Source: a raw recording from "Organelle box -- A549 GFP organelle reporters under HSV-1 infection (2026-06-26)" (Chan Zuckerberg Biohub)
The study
Live A549 human lung adenocarcinoma cells, each well carrying one GFP-tagged marker, are left uninfected or given mCherry-tagged herpes simplex virus 1 (HSV-1) at MOI 3 and imaged on a spinning-disk confocal every 3 h.

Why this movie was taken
It is one of 32 infected fields (wells B4, C4) filmed with this marker, alongside 9 uninfected fields (well A4); it was not chosen for what it shows and may be uneventful. This is well B4. Top left: GFP-tagged ACTB (actin cytoskeleton), a maximum projection that may not span the cells' whole depth. Top right: label-free phase, one plane. Bottom left: the virus's mCherry, which fills infected cells, one plane. Bottom right: Hoechst (DNA), one plane. There are seven frames, at 0, 3, 6, 9, 12, 15 and 18 h after virus was added; 0.352 µm per pixel. Cells can move, divide or detach unseen between frames. Fluorescence is shown with gamma 0.7 and fixed contrast, and the brightest parts can saturate; bleaching, drift and focus are uncorrected. Fields of one well may overlap and are not independent replicates.

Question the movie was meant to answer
What, if anything, changes in the actin reporter, cell shape, viral mCherry and DNA stain over 18 h after HSV-1 is added, and when?

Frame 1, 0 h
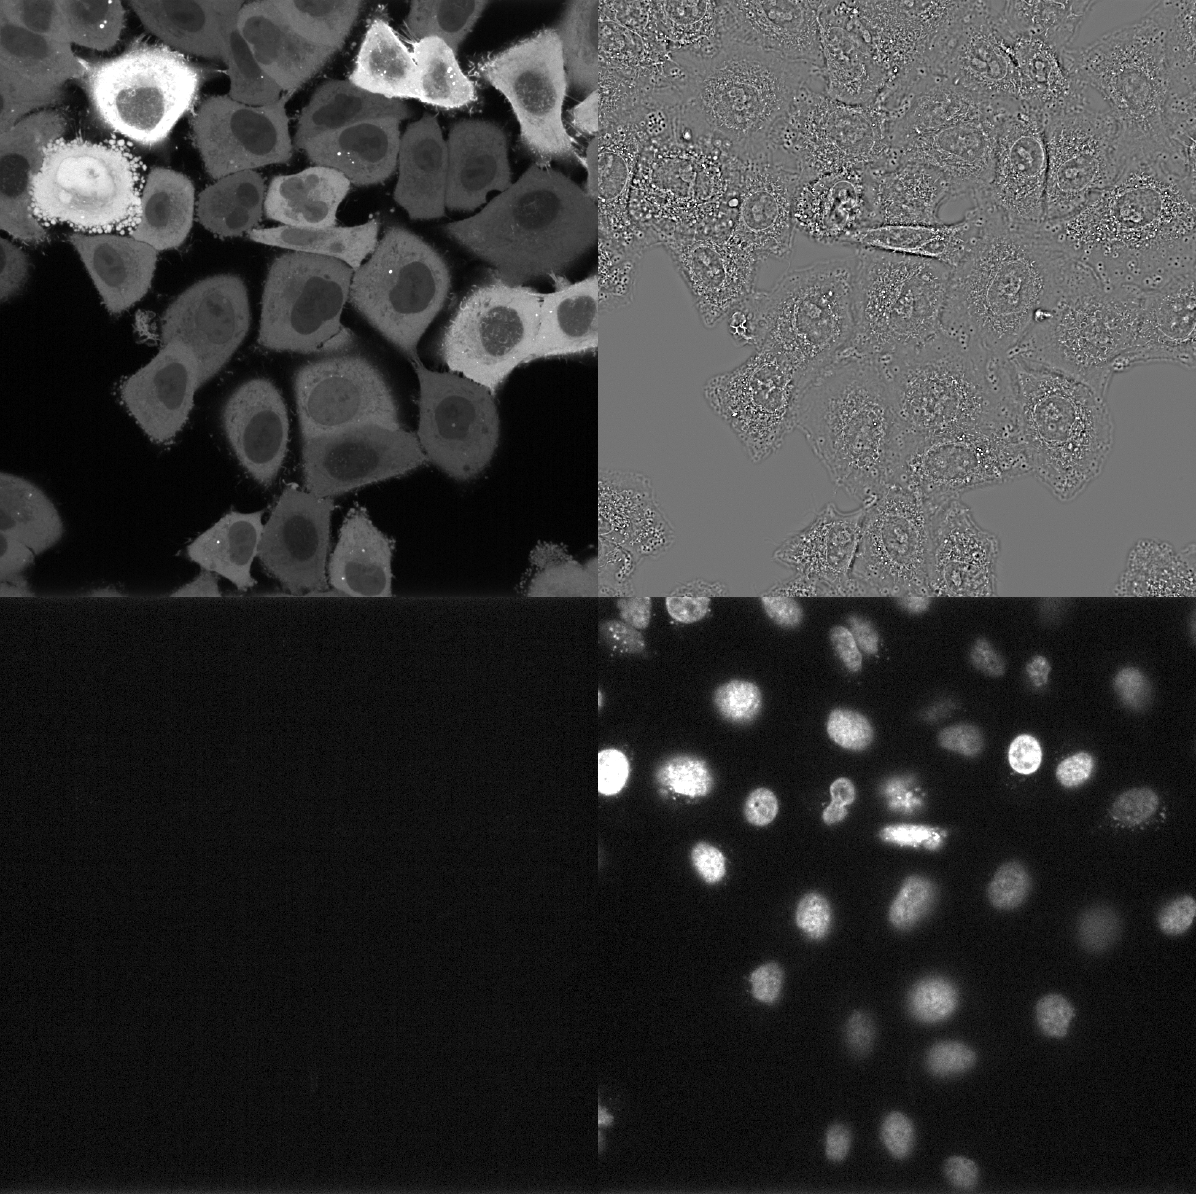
These A549 cells form a flat epithelial island with open substrate around it. In such cells actin cycles between soluble monomers and filaments, which build the cortex, protrusions and cell-cell contacts. GFP-ACTB reports both pools. Here it lies mostly diffuse in the cytoplasm and is dimmer in nuclei, with fine spikes at free edges and few obvious stress fibres, so much of the visible reporter is probably unpolymerised, or filaments are hidden beneath that haze. Expression varies widely between cells, so each cell is best compared with itself.

HSV-1 normally enters by membrane fusion, sends its capsid along microtubules to a nuclear pore, and transcribes and replicates its DNA in the nucleus. The experiment asks how this takeover alters host actin, shape and chromatin. At MOI 3, random uptake would leave about 5% of cells without an infectious particle in the first round, if the titre holds for A549.

The cells have no detectable viral mCherry yet, as expected before viral gene expression; this does not show whether virions have attached. Most are spread, with oval, textured Hoechst-stained nuclei. One strongly expressing cell is already ringed by round blebs, and a few nuclei are lobed or unusually bright, so those abnormalities predate any visible infection and cannot later be credited to the virus.

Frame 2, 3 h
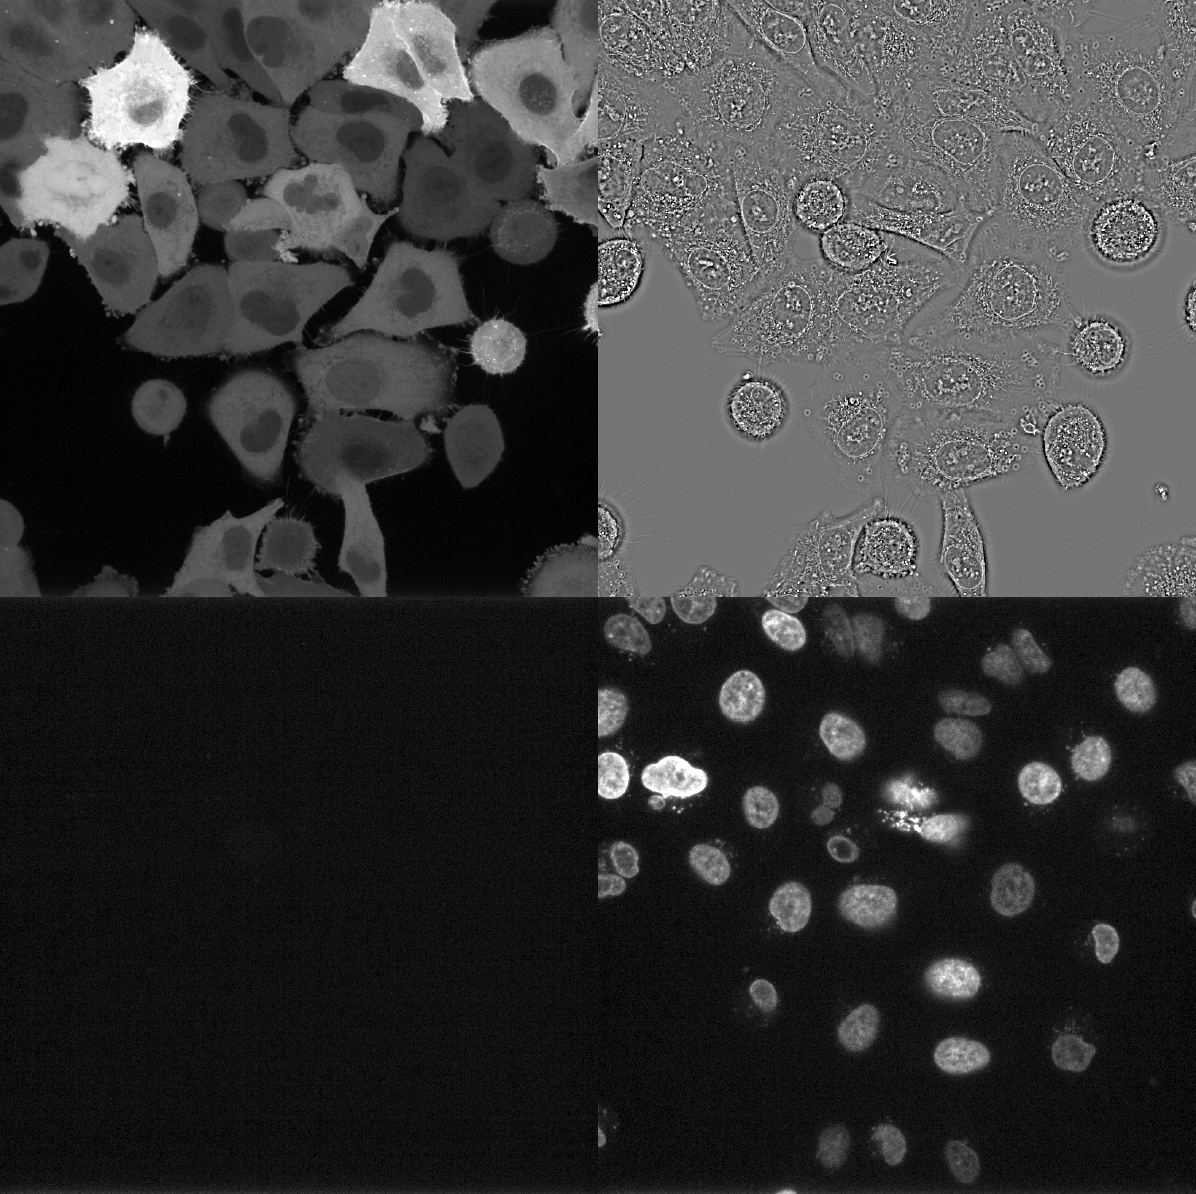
Part of the island has rounded up while neighbours stay spread, so adhesion and cortical tension have shifted cell by cell. At least six cells, several on the free edge, have pulled in to phase-bright balls or compact shapes; one strongly expressing cell still trails thin GFP-ACTB-containing retraction fibres, suggesting that its body contracted while some anchor points held. Their nuclei look small, some with a Hoechst-stained rim, and none shows mitotic chromosomes, which argues against division, although rounding also moves nuclei relative to the single plane.

HSV-1 is known to round cells within hours as early genes act, so infection is a plausible cause. Uninfected wells stay spread over the same 3 h, apart from a few dividing or compact cells, which makes imaging or routine culture an unlikely cause. Viral mCherry is absent from most of the rounded cells, with a barely detectable haze over one mid-island, perhaps the first expression. A response to incoming particles or to another component of the inoculum therefore remains possible.

The previously blebbing cell has lost its blebs and carries short spikes, so its blebbing was reversible rather than terminal.

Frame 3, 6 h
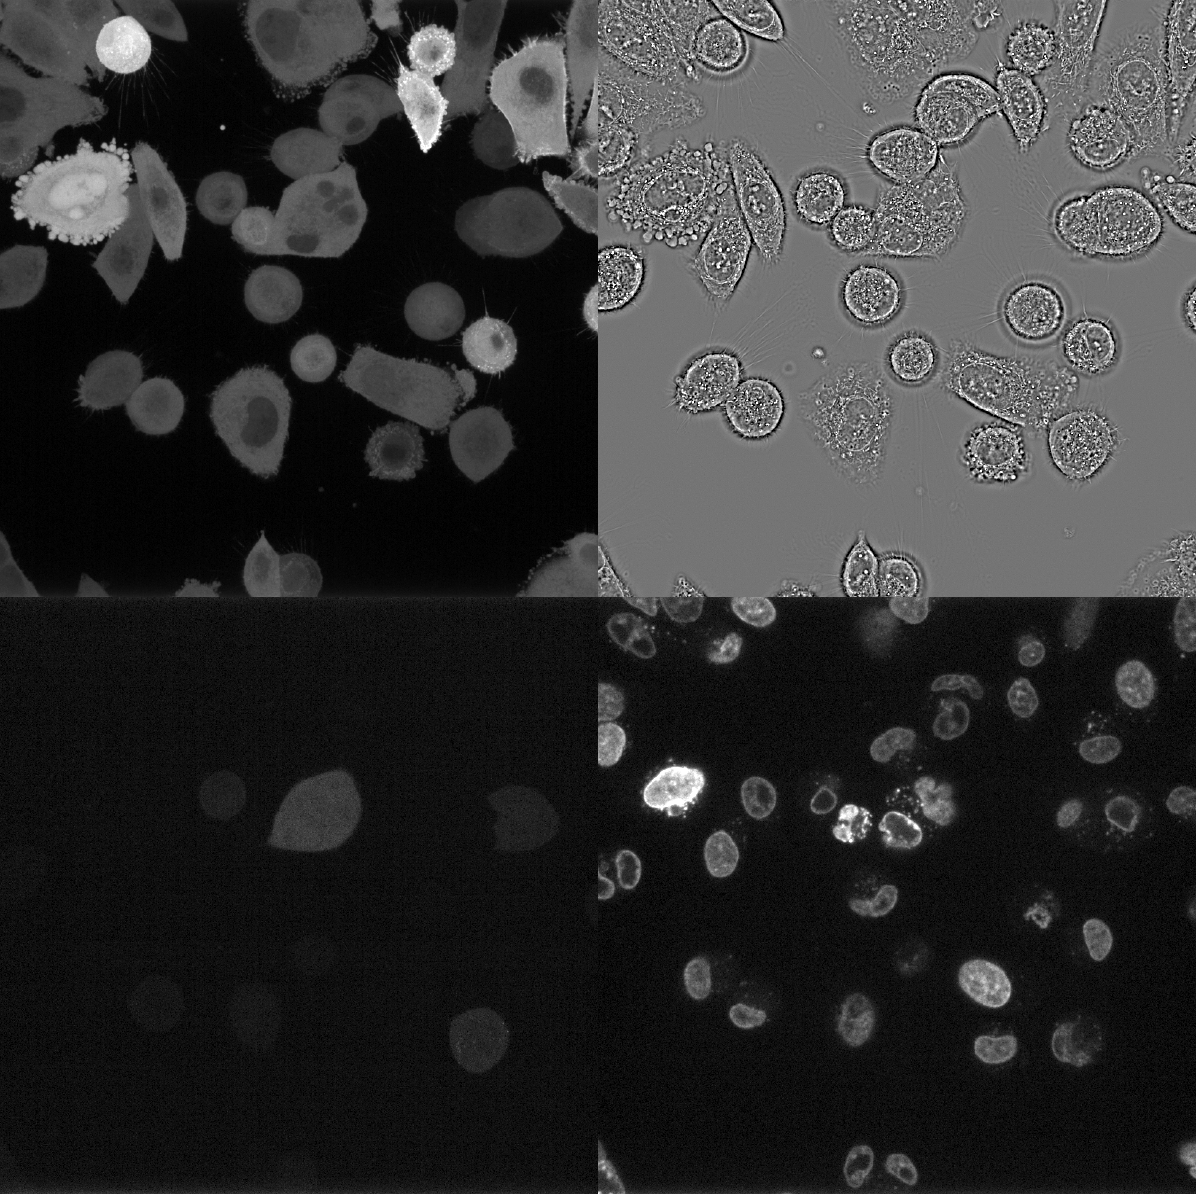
The island has come apart: most cells have let go of their neighbours and contracted, leaving bare substrate where a sheet stood at 3 h. Cell-covered area falls from about 68% to 44% of the field, whereas uninfected wells keep spreading. Cell-cell and matrix adhesion have probably failed while cortical tension persists. Many balls carry radial retraction fibres, and the strongly expressing spiky cell at the island's upper edge has become one, so its actin reporter is gathered rather than clearly lost.

Viral mCherry is now plain in four cells and faint in several more, brightest in a multinucleate or multilobed cell mid-island. At least two of the four were already compact at 3 h, supporting infection as a cause of rounding. Yet many round cells remain negative, so rounding can precede detectable reporter, or has another cause.

More nuclei have Hoechst-stained rims and hollow centres, as when replication compartments push chromatin outward in HSV-1 infection (PMC6832731); one small cell's DNA is in bright clumps, possibly dying. The early blebbing cell blebs again, still without clear mCherry.

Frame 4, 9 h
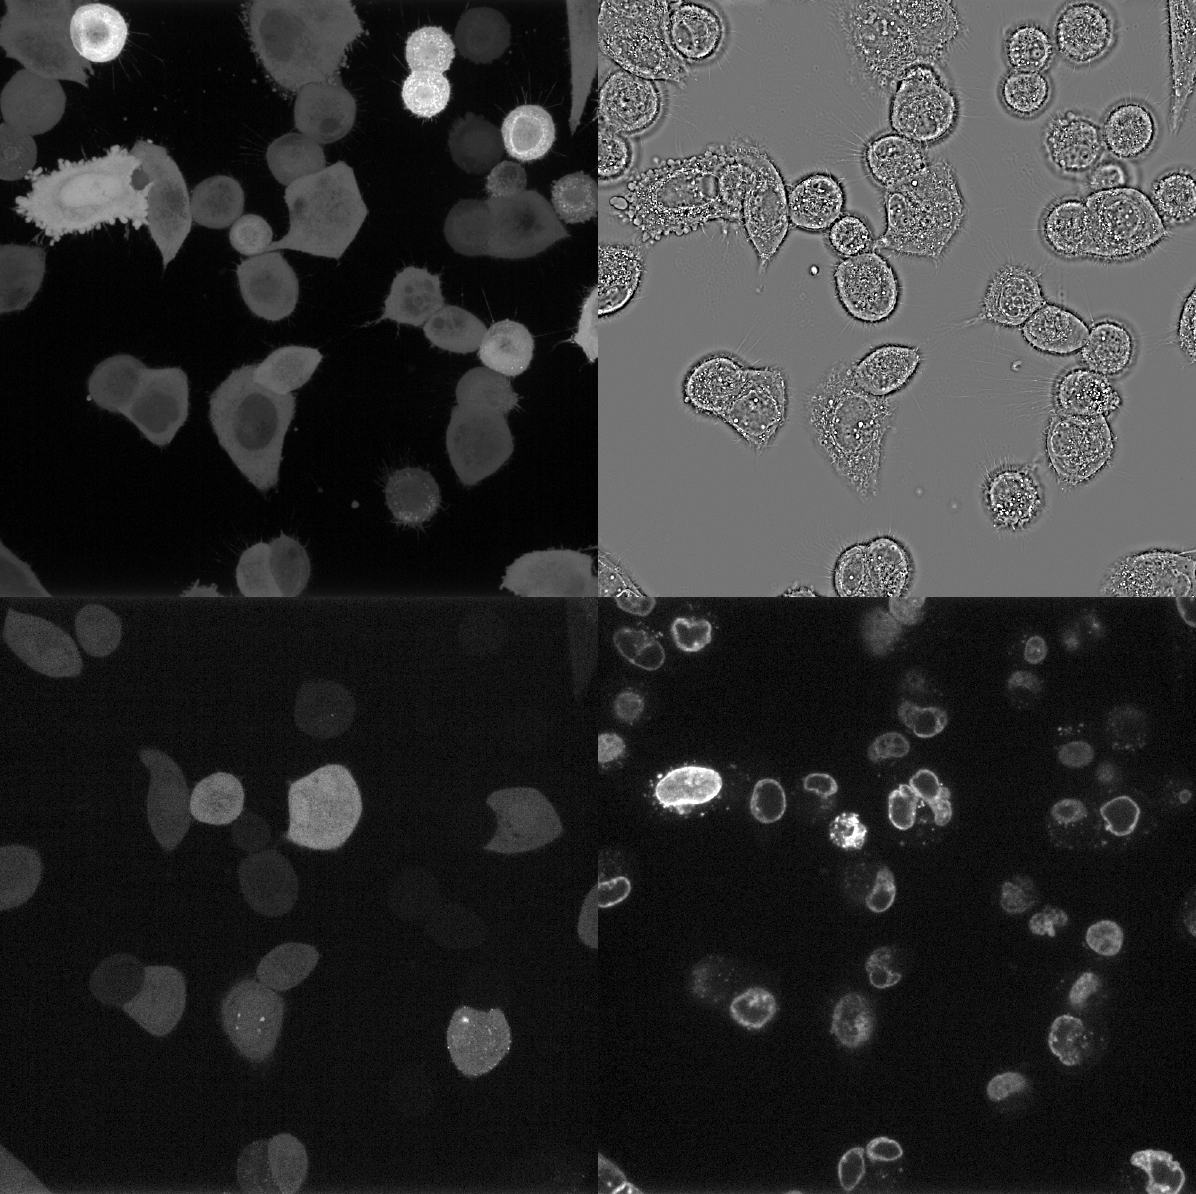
Viral gene expression has moved from a few cells to much of the field: about twenty now show clear mCherry, and a few more are just above background. The multinucleate cell is still brightest, about threefold up since 6 h, and a small round cell near it has risen about sevenfold, so expression is both spreading among cells and rising within them. Staggered onset in one inoculated population could explain this without new spread.

Chromatin changes alongside it. The multinucleate cell's nuclei, only partly hollow before, now have clear Hoechst rims, as does the newly positive spindle cell beside the blebbing one, consistent with replication compartments pushing chromatin outward.

Rounding is not one-way. In the lower pair, one mCherry-positive ball has become angular again, and other balls have become oval or spindle-shaped and touch neighbours, so some adhesion and actin remodelling persist. Meanwhile, large spread cells have contracted. Several of the strongest GFP-ACTB expressers, including round ones and the blebbing cell, still lack clear mCherry; delayed infection or a reporter-related effect is possible. Actin stays mostly diffuse with short spikes, without clear loss.

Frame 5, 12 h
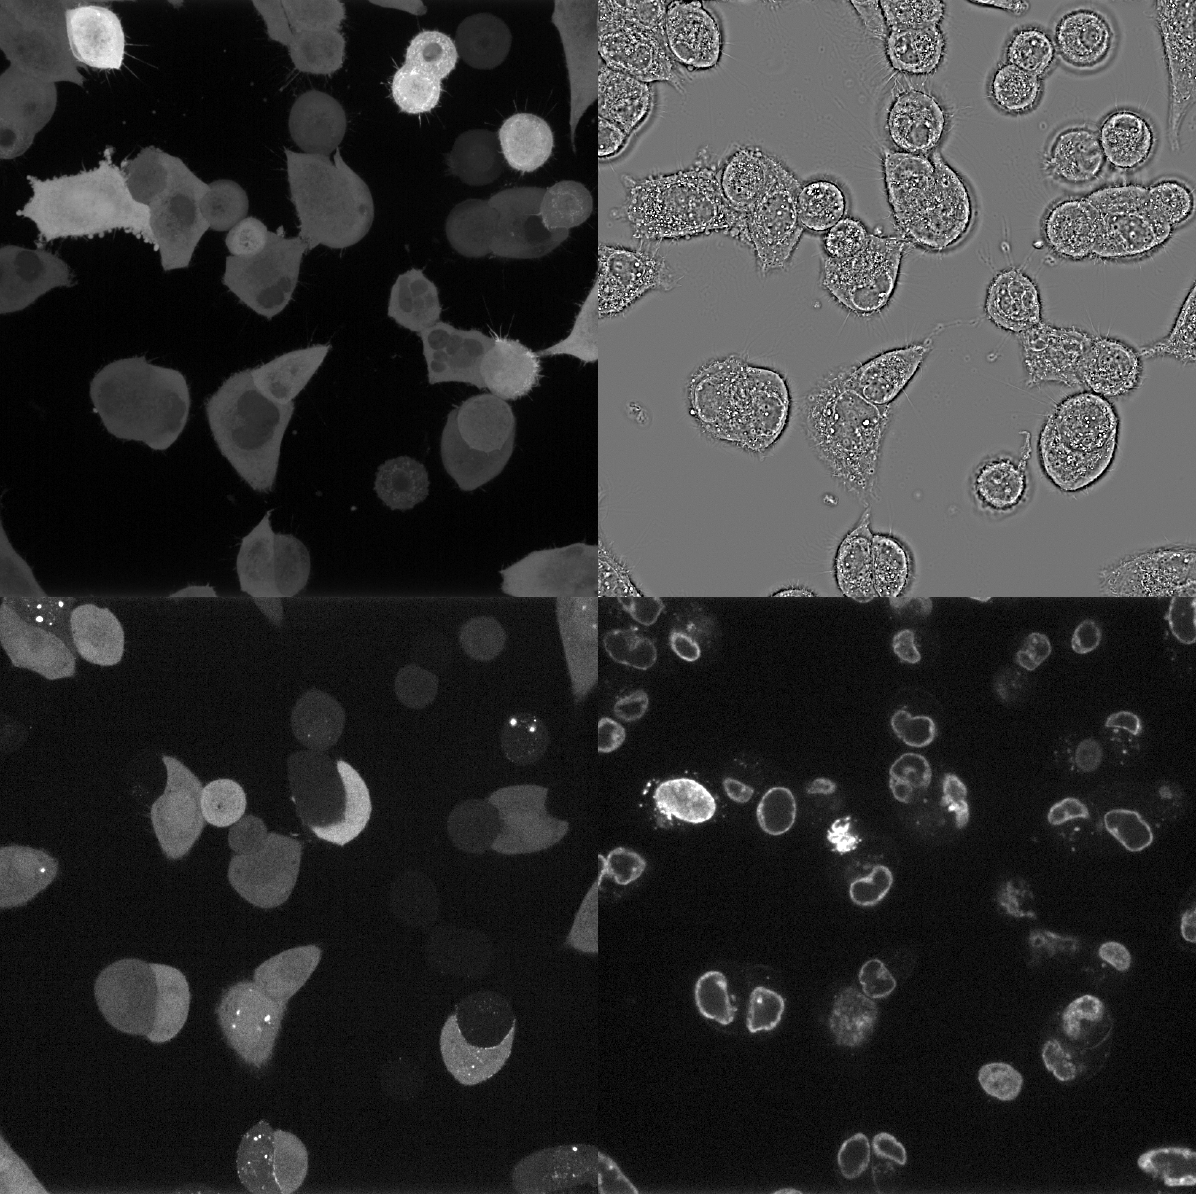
Infection is moving into its later phase in most cells. mCherry has risen in many already-positive cells, including the lower-left pair, and has appeared in one of the two strongly GFP-ACTB-expressing balls near the upper edge. That late onset favours delayed expression over resistance, although the blebbing cell still has little mCherry; its blebs have again given way to short projections.

Hollow, Hoechst-rimmed nuclei are now the common form, as in both cells of the lower-left pair, consistent with replication compartments filling nuclear interiors.

Cells are also re-adhering: several balls have flattened into polygons or packed into smooth-edged pairs. Sharp mCherry boundaries within these pairs, notably beside the brightest multinucleate cell, argue against cytoplasmic fusion. GFP-ACTB remains diffuse with spikes, so rounding did not exhaust actin remodelling.

The small cell with clumped DNA has condensed further, fitting death or mitotic arrest. Bright mCherry puncta in several cells could be lysosomes or aggregates; the marker cannot identify them as virions.

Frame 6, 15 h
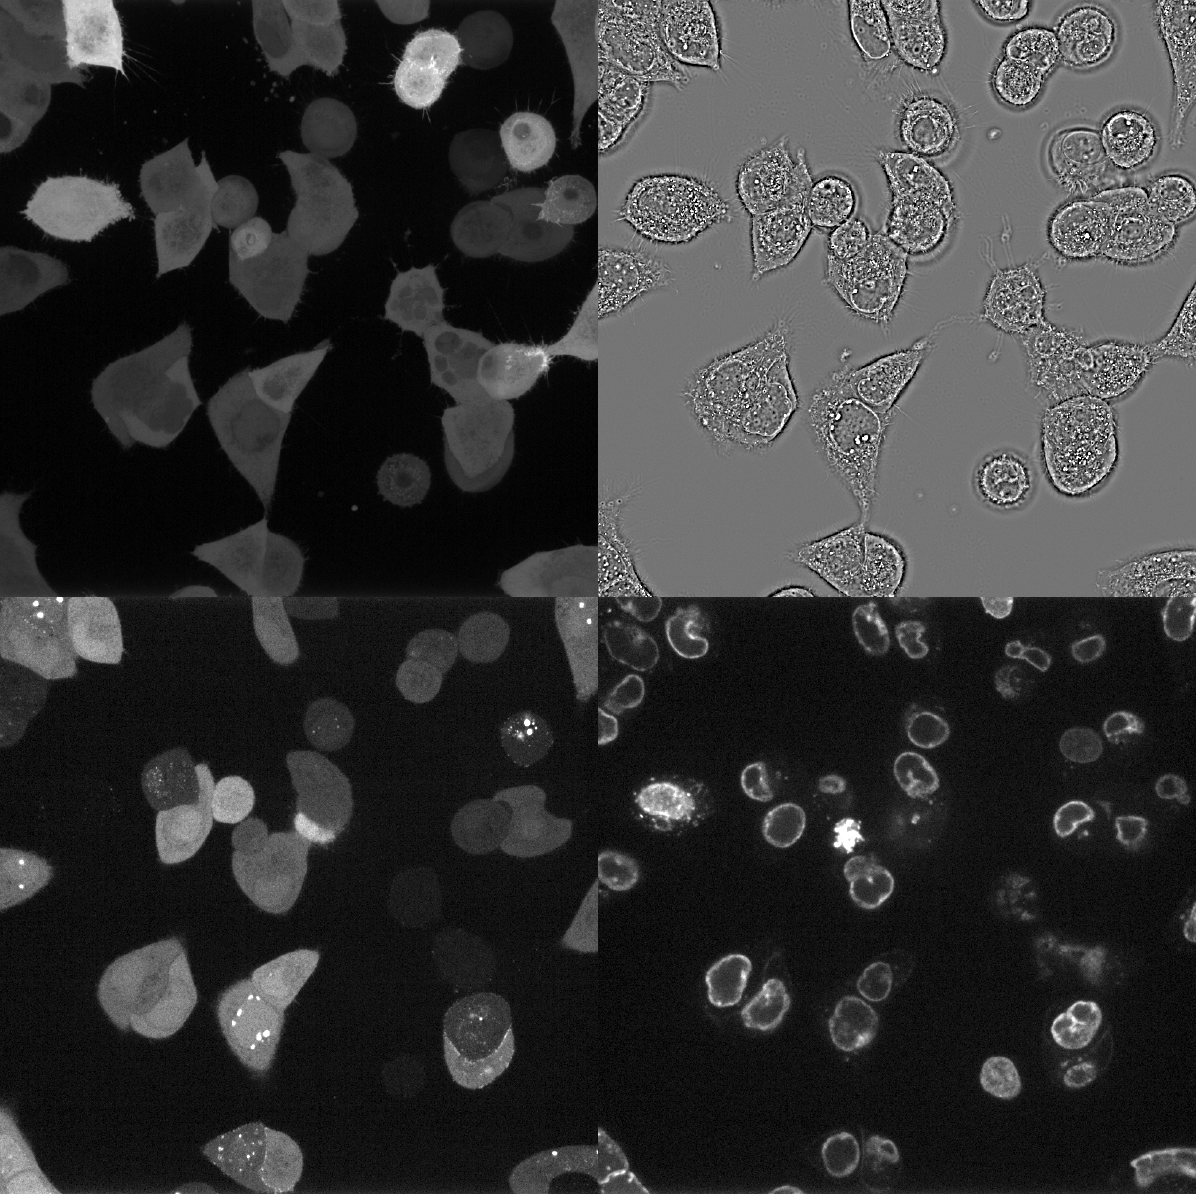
Late starters are catching up, so most cells in focus now express viral genes. Both strongly GFP-ACTB-expressing balls near the upper edge are mCherry-positive, as is the almost dark round cell that was pressed against the blebbing one, now polygonal, and the dimmer cell of the lower-left pair is approaching its partner. Staggered first-round infection still fits, though by 15 h secondary spread is possible. The small isolated ball is a slow, weak expresser, its mCherry creeping up since 9 h. The blebbing cell, another strong GFP-ACTB expresser and one very dim round cell remain near background and keep Hoechst-filled nuclei, which strengthens the link between infection and hollow chromatin.

The brightest multinucleate cell, already a crescent at 12 h, now shows only a small wedge, with its nuclei no longer clear. It may have shrunk or slid out of plane; its still-sharp boundary argues against fusion.

Infected cells continue to respread into points and polygons. One former spiky ball has flattened too, with GFP-ACTB concentrated toward a neighbour, probably as filaments, but this is the near-negative strong expresser, so its recovery may not reflect infection. The clumped DNA persists without separating, which excludes ordinary mitosis. Enlarged perinuclear mCherry puncta near phase-visible vesicles favour lysosomes or vacuoles.

